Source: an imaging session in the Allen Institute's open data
# Contrast changes which cells fire in upper-layer mouse V1, and the strongest grating quiets them

In this patch of primary visual cortex (V1), the excitatory cells were together about as active in front of a blank grey screen as in front of a moderate grating. The strongest grating, after a brief burst, made them quieter than either. Raising the contrast mainly changed which cells were active. One small group fired on grey, another favoured very faint stripes, and others followed at middle and high contrast, in an overlapping relay.

Strong gratings kept the population quiet at every speed, but slow ones left the deepest lull behind. Running pushed the other way, boosting both visual responses and the cells that preferred an empty screen.

## The circuit and the experiment

Layer 2/3 of V1 receives visual signals from layer 4, mixes them with input about the animal's state, and passes the result to other cortical areas. Its excitatory cells are held in check by local inhibitory neurons. Somatostatin (SST) neurons inhibit them, and VIP neurons can release them by inhibiting the SST neurons. Only excitatory cells, of the Cux2 line, were recorded here, so everything said about inhibition is inference.

The mouse was a 16-week-old female expressing the calcium indicator GCaMP6f, head-fixed on a running disc. Eight planes, 400 µm wide and 75 to 250 µm deep, were imaged about 9.5 times a second for an hour. They held 615 cell bodies, counting cells seen in two planes once. Activity is given as percent change in fluorescence, or as firing inferred from it.

She had no task, so the session says nothing about learning. She watched 1,120 trials, each two seconds of a grating drifting in one of eight directions and then one second of grey. Twenty-seven trials were blank. In two blocks, contrast varied from 5% to 80% at a drift rate of 1 Hz. In two others, drift rate varied from 1 to 15 Hz at 80% contrast. Six minutes of grey divided the session in half. She ran on 17% of trials, at about 6.5 cm/s, mostly in the first half.

Gratings reliably raised the fluorescence of 183 cells (30%) by at least 10%. I call these grating cells. They were sharply tuned, which calcium signals tend to exaggerate: the typical cell gave 2% of its best response to a direction 45° away, and 13% to the opposite direction. Another 36 cells were mainly suppressed by gratings, three fired chiefly when gratings ended, and 393 did little.

## Most grating cells have a favourite contrast

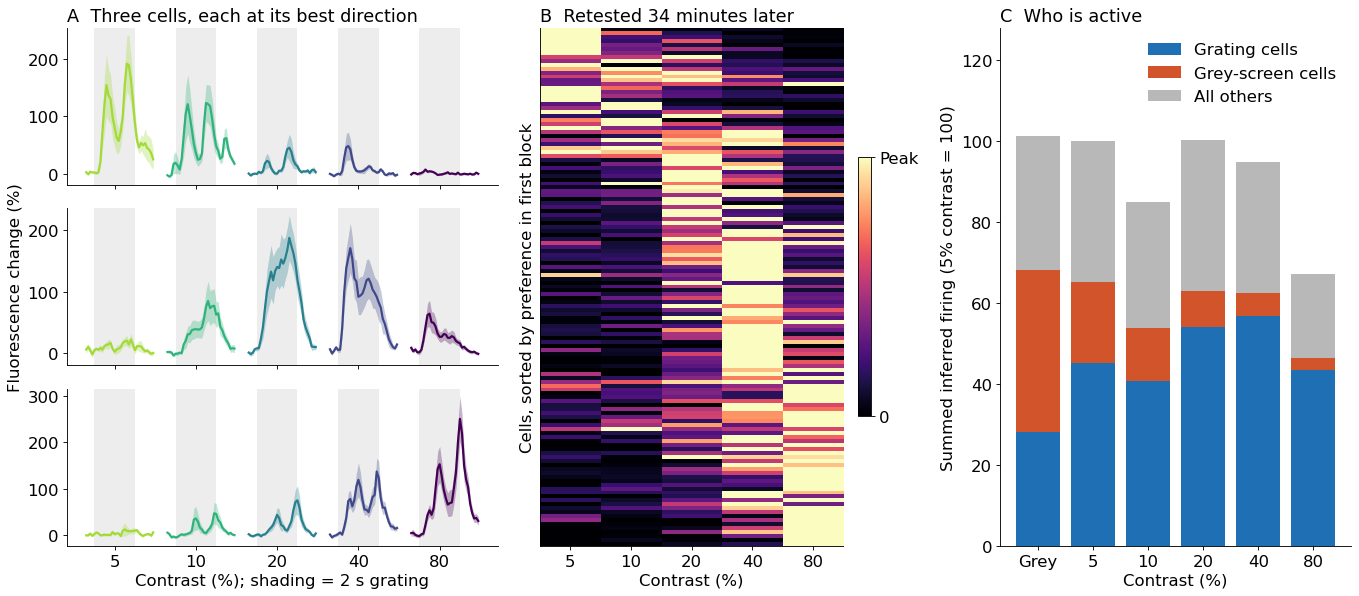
Of the 136 cells driven in the contrast blocks, only 42 responded best at 80%. Forty-three preferred 40%, 26 preferred 20%, nine preferred 10% and 16 preferred 5%. Thus 69% peaked below the highest contrast, and in 51 cells the decline was significant in that cell alone. Panel A shows three clear examples. The first responds vigorously at 5% and not at all at 80%.

The decline was steep. On trials not used to find their preference, cells that peaked below 80% gave only 39% of their best response to the 80% grating. The figure was 45% with the mouse standing still. It was 44% with no correction for neuropil, the glowing mesh of axons and dendrites around each cell body. Preferences also lasted. In a block 34 minutes later, 64% of cells chose exactly the same contrast, against 25% by chance (panel B).

The faint-preferring cells were neither feeble nor merely spontaneously active. Those preferring 5% had a median peak response of 35%, against 19% for those preferring 80%. The 25 cells preferring 5–10% were typically silent on blank trials and for stripes at right angles to their favourite. At this slow drift they needed a particular pattern, and they needed it to be weak.

Millman and colleagues (eLife, 2020) likewise found layer 2/3 excitatory cells more active at low contrast than at high, with low-contrast preference more common than in deeper layers. In their study, VIP neurons responded at low contrast and SST neurons at high contrast. The probable mechanism here is a race between a cell's tuned excitation and an inhibition that keeps growing with contrast. A cell whose excitation levels off early is overtaken early. This session suggests that the crossing point is a stable property of each cell, and that neighbouring cells spread it across the whole 16-fold range tested.

## A few cells fill the grey screen with activity

Summed over the population, inferred firing was nearly flat from a blank screen to 40% contrast (panel C above). Taking the total at 5% contrast as 100, it was 101 on grey, 85 at 10%, 100 at 20% and 95 at 40%. At 80% it fell to 67. Other measures put that drop between 24% and 53%. It appeared in both contrast blocks and when the mouse was still. The quiet took time: the 80% grating first set off a burst, and during its last second firing was half the grey-screen level.

The flat total hides an exchange. From grey to 40% contrast, the grating cells' contribution doubled, from 28 to 57, while that of the suppressed cells fell from 40 to 6. I call these grey-screen cells. Without them, the population fired no less at 80% than on grey.

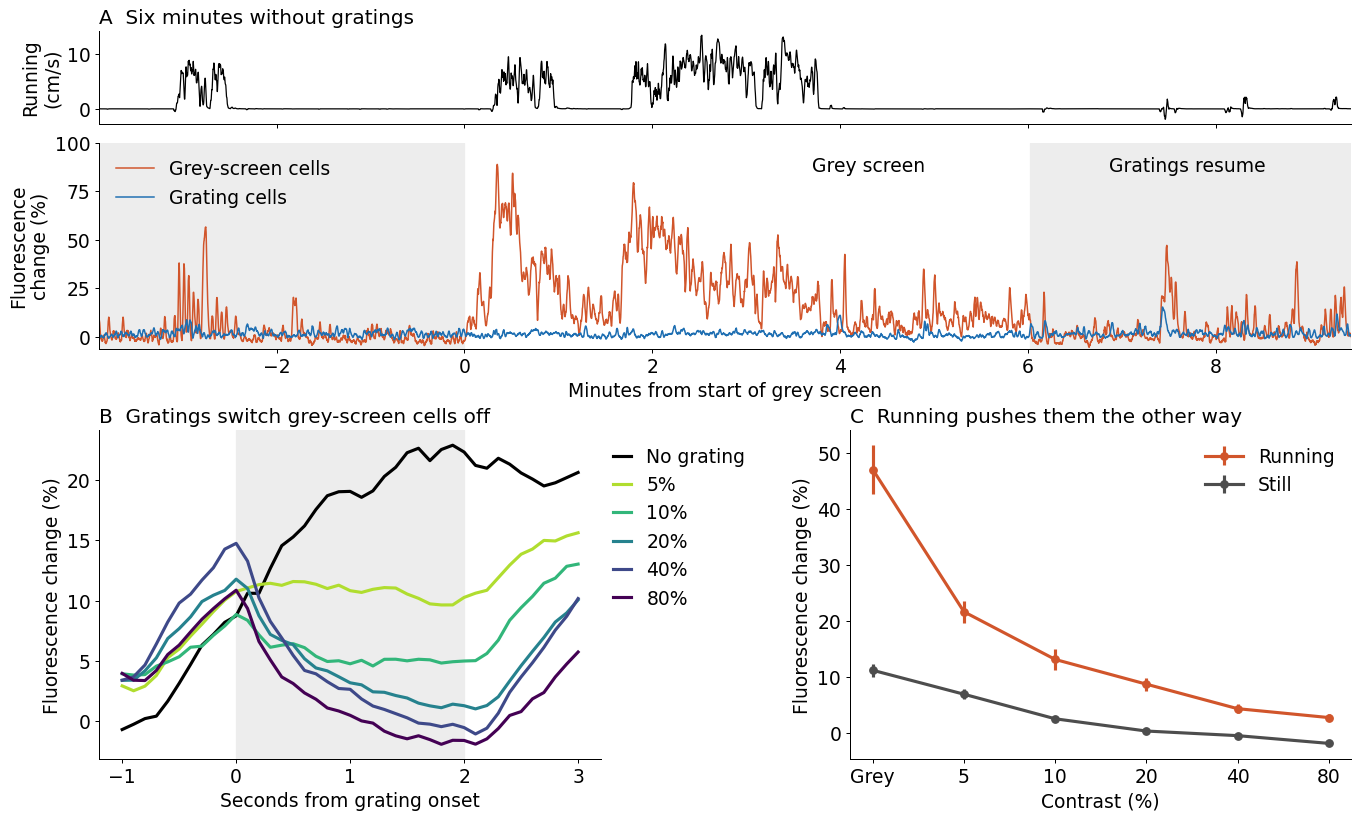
Their activity climbed whenever the screen was empty, even in the one-second gaps, and turned down about a tenth of a second after a strong grating appeared (panel B; shading marks gratings). It averaged 21% on blank trials, 11% at 5% contrast, 5% at 10% contrast and about zero from 40% upward. The suppression was repeatable: of 31 such cells identified from the first half of the session alone, 30 were suppressed again in the second. In that stricter test, 10% contrast halved their activity, while the effect of 5% was less certain.

During the six minutes of grey, these 6% of cells produced up to half of the population's fluorescence signal and 31% of its inferred firing, or 23% while the mouse stood still. Twelve of them supplied most of that. Much of the "spontaneous activity" of this patch therefore belonged to a small, specific group.

Suppression by contrast is typical of VIP neurons and was rare among excitatory cells in Millman's study. These cells are excitatory by their genetic label, although their identity was not checked further. They probably receive steady non-visual excitation, together with visual inhibition that no tested grating could outweigh. They may be the far end of a continuum, since 11 of the 25 faint-preferring cells were also suppressed overall by strong gratings.

## Running and contrast pull in opposite directions

On the long grey screen, running tripled the grey-screen cells' mean activity, from 12% to 38%. Twenty-eight of the 36 increased, although about a dozen supplied most of the rise. Their activity rose and fell with each of the two running bouts (panel A above), so slow drift does not explain it. Grating cells stayed nearly silent, going from 1.1% to 1.7%.

Contrast largely cancelled this drive. During running, grey-screen cells averaged 47% on the seven blank trials, 13% at 10% contrast and 3% at 80% (panel C). A brain-movement artefact would not be expected to vanish when stripes appear. These 36 cells were enough to tell running from stillness with 91% accuracy, where chance is 50%. Thirty random cells reached 65%, although all the other cells together did about as well as these 36.

Grating cells showed the familiar boost from running, which was far larger with their preferred stimulus. With that stimulus identified in the second half of the session, the median response in the first half was 16% at rest and 33% during running, and 116 of 155 cells increased.

One excitatory or disinhibitory signal could explain both effects. It would make cells near threshold fire outright, and amplify the rest only when vision brought them close. Grey-screen cells may thereby signal something like "active, but seeing nothing". Their activity began climbing a few seconds before both bouts, which hints at arousal rather than locomotion itself, but no pupil measurements were available.

## Some faint-preferring cells answer strong gratings that move faster

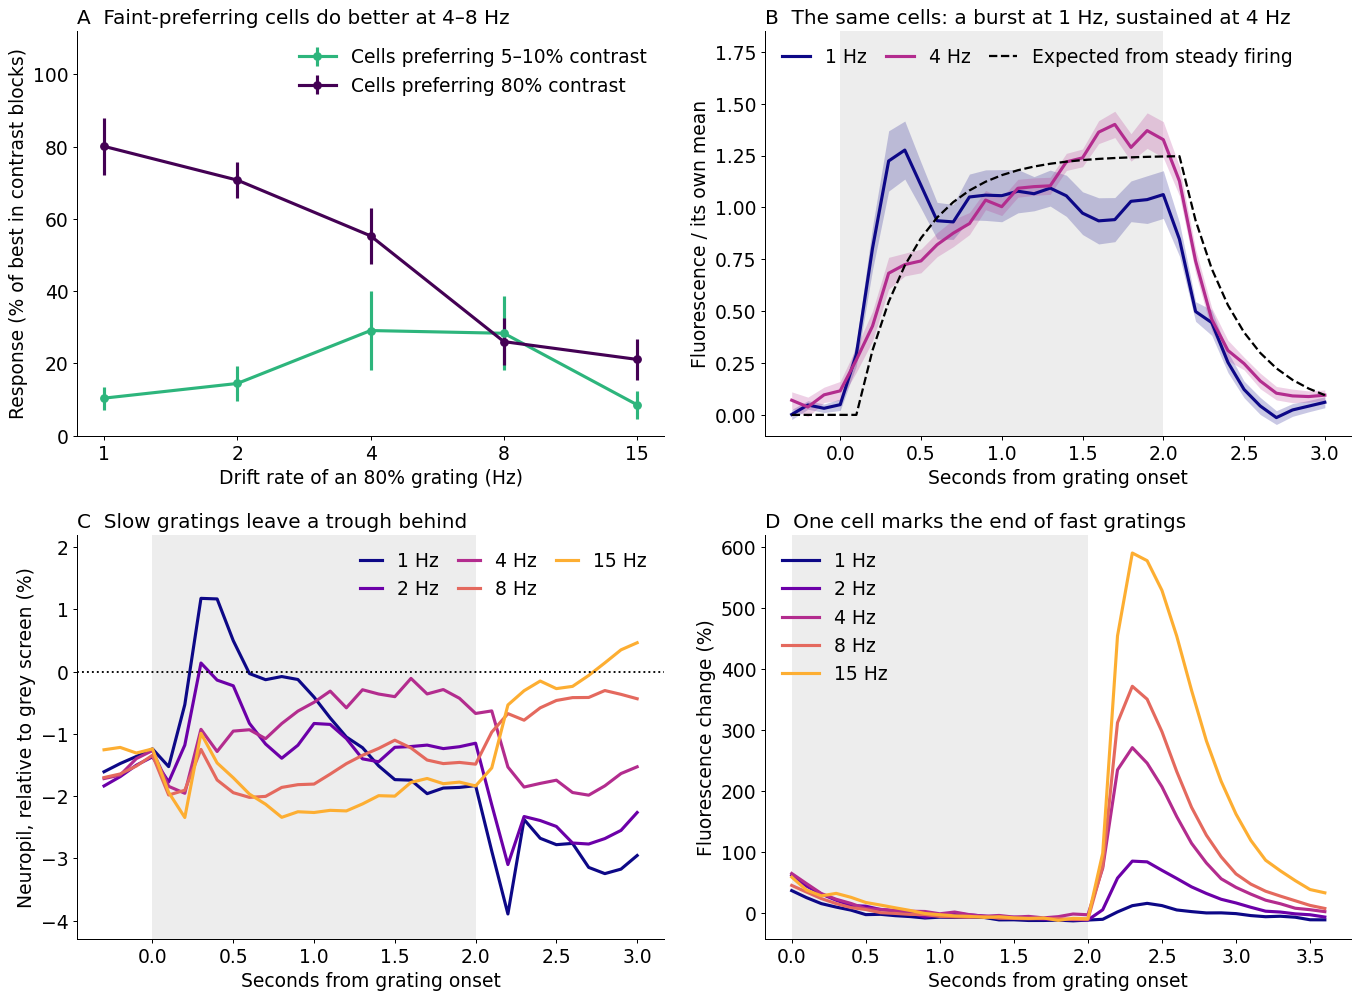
The 129 cells driven in the speed blocks covered the whole range. Thirty-one preferred 1 Hz, 17 preferred 2 Hz, 41 preferred 4 Hz, 18 preferred 8 Hz and 22 preferred 15 Hz.

Unexpectedly, some cells that ignored a strong slow grating answered a strong fast one. At 80% contrast, the 25 faint-preferring cells together gave 10% of their best response at 1 Hz, 29% at 4–8 Hz (p = 0.01) and 9% at 15 Hz (panel A). The gain appeared at their preferred direction, was absent at right angles to it, and held when the mouse was still. It was uneven, with the median cell reaching only 14%. But of the 12 cells that responded reliably in the speed blocks, 11 preferred 4 or 8 Hz. Cells that preferred high contrast went the other way, from 80% at 1 Hz to 26% at 8 Hz.

Speed also changed the time course. In 45 cells driven at both 1 and 4 Hz, the 1 Hz response arrived promptly and grew no further, while the 4 Hz response kept climbing (panel B). Its second half was 1.7 times its first, against 1.0 at 1 Hz, and 36 of the 45 cells differed in this direction. Because the indicator's signal accumulates, steady firing alone would give about 1.5. So firing was sustained at 4 Hz, whereas at 1 Hz it began with a burst and waned.

My guess is that the inhibition recruited by strong gratings follows 4–8 Hz motion less well than these cells' excitation does. But faint gratings were never shown at those speeds, so the cells may simply prefer faster motion and be as suppressed as ever. Speed did not bring the general release expected if fast stripes merely looked faint. Grey-screen cells stayed silenced at every drift rate, and summed firing remained at 43–62% of its grey-screen level, highest at 4 Hz.

## Slow gratings leave a trough behind

The neuropil, which pools the activity of many cells' processes, showed a lasting after-effect (panel C above). Between 0.4 and 1 second after a 1 Hz grating ended, it lay below its grey-screen level by an amount that grew with contrast: 0.3% after the faintest grating, 2.3% after 20% contrast and 3.6% after 80%. Speed abolished this. In the speed blocks, the trough was 2.7% after 1 Hz, 1.6% after 4 Hz and absent after 15 Hz. It appeared at all eight depths and in the stationary mouse.

Slow and fast gratings thus ended in opposite ways, although the neuropil was about equally low just before they stopped. When a 15 Hz grating vanished, it sprang back. When a 1 Hz grating vanished, it dropped further within 0.2 seconds.

Dilating blood vessels can dim fluorescence and may contribute to the late part of the trough. But the initial drop is too quick for that, and the cell bodies show a similar pattern. Their clear calcium transients fell to a fifth of the grey-screen level after 1 Hz gratings, and to half after 15 Hz. The cost to the next stimulus was modest. Responses were 12% smaller after a slow grating than after a fast one (p = 0.01), and a similar effect of preceding contrast was not significant.

A plausible reading is that slow gratings build up both excitation and a longer-lasting brake, such as slow inhibition or adaptation. When the stimulus ends, excitation stops first and exposes the brake. In this circuit, one second of grey is not a return to rest.

## Three cells announce that a grating has ended

Three cells were usually silent during strong gratings and then gave very large bursts when they ended. The most striking, 125 µm deep, fired after 109 of the 111 gratings at 15 Hz, whatever their direction (panel D above). It fired after only 11% of the 1 Hz gratings in those blocks, and after none of the 27 blanks. Its fluorescence reached half its peak in about 0.2 seconds and rose by about 600%. A second cell, 118 µm away, fired after 94 of the 111 fast gratings. Running roughly doubled both responses.

The third cell was their mirror image. It fired after 64% of strong 1 Hz gratings and much less after fast ones, and running cut its response to a fifth.

Responses to a sudden halt of visual motion are often read as prediction errors. Muzzu and Saleem (Cell Reports, 2021) found them with stimuli unrelated to the animal's movement, and attributed them to a preference for slow motion amplified by running. Here the gratings vanished rather than halted, and the cells needed no running. Two of them did respond during weaker slow gratings, but the strongest had no comparable response to any slow grating. Rebound from speed-dependent inhibition is my guess, although a change in the monitor's brightness after fast gratings was not ruled out. Three cells show that such responses exist, but cannot say how common they are.

## Direction survives the change of cast

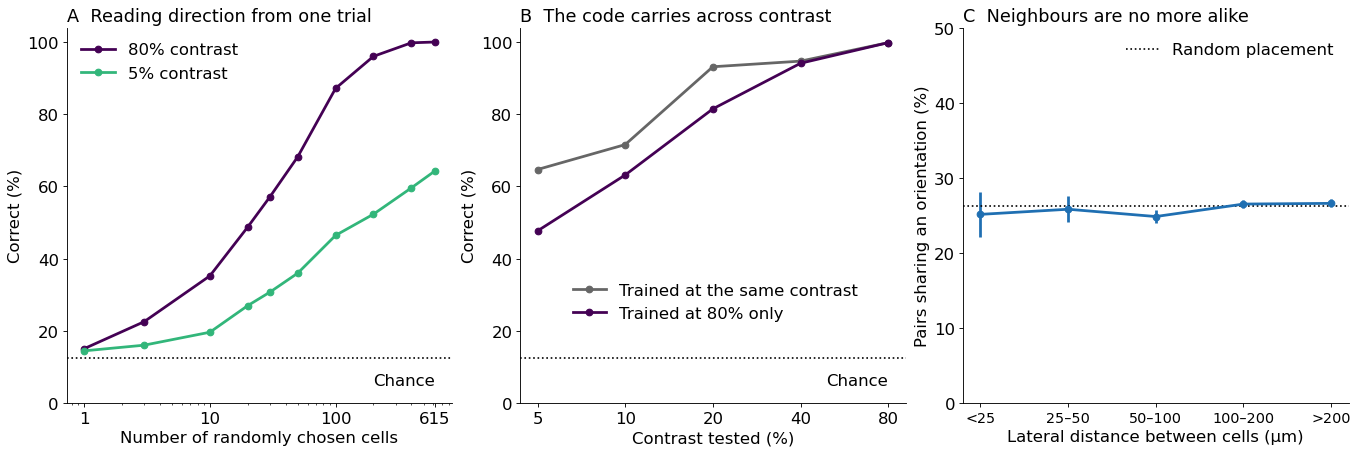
Faint and strong gratings recruited largely different cells. Of 72 cases in which a cell responded to a direction at 5% contrast, only 19 still did so at 80%. Yet the population reported direction throughout. At 80% contrast, a simple weighted readout of 30 random cells identified which of eight directions was shown on 57% of new trials, where chance is 12.5%. One hundred cells reached 87%, and 200 reached 96% (panel A). At 5% contrast, all 615 cells reached 65%, roughly what 50 cells achieved at 80%.

A readout trained only at 80% contrast was still right on 81% of trials at 20% contrast, and on 48% at 5% (panel B). This argues against fully separate codes for faint and strong stimuli. The likely reason is that contrast and speed alter how much a cell fires more than what it prefers. Of 82 cells driven in both kinds of block, 64 kept exactly the same best direction. The population also identified which of the five contrasts was shown on 69% of trials, against 20% by chance.

No map was evident. Grating cells within 50 µm of each other shared a preferred orientation 26% of the time, and cells more than 200 µm apart did so 27% of the time (panel C). Preferred contrast and speed showed no clear trend with depth, with rank correlations weaker than 0.2, and neighbours were no more alike in either. Grey-screen cells occurred in every plane. Shared trial-to-trial fluctuations followed function instead. The correlation was about 0.1 between similarly tuned cells, near zero between unrelated ones, and changed little with distance. This fits the known tendency of similarly tuned cells to connect, although common input would do the same.

## Most cells said little

The remaining 393 cells, 64% of the total, had no strong response to anything shown. They were quiet in general. The typical one produced seven clear transients in the hour, against 53 for a grating cell, and 158 produced fewer than five. Their recordings were no noisier, but dimness may hide some responses: grating cells made up 20% of the dimmest quarter of cells and 40% of the brightest.

The boundary is soft. Halving the required response to 5% would raise the number of grating cells from 183 to 243. Together the quiet cells still revealed the direction of a strong grating on 82% of trials. Some of that is probably borrowed from the neuropil, which itself carried direction, because their clear transients alone gave 55%.

The narrow tuning of the responsive cells suggests why so many were quiet. If a cell needs the right direction, speed and contrast together, a set of gratings with one stripe width will often miss it. In this mouse, testing only with the strongest slow grating would have missed or underestimated most of the cells that did respond.

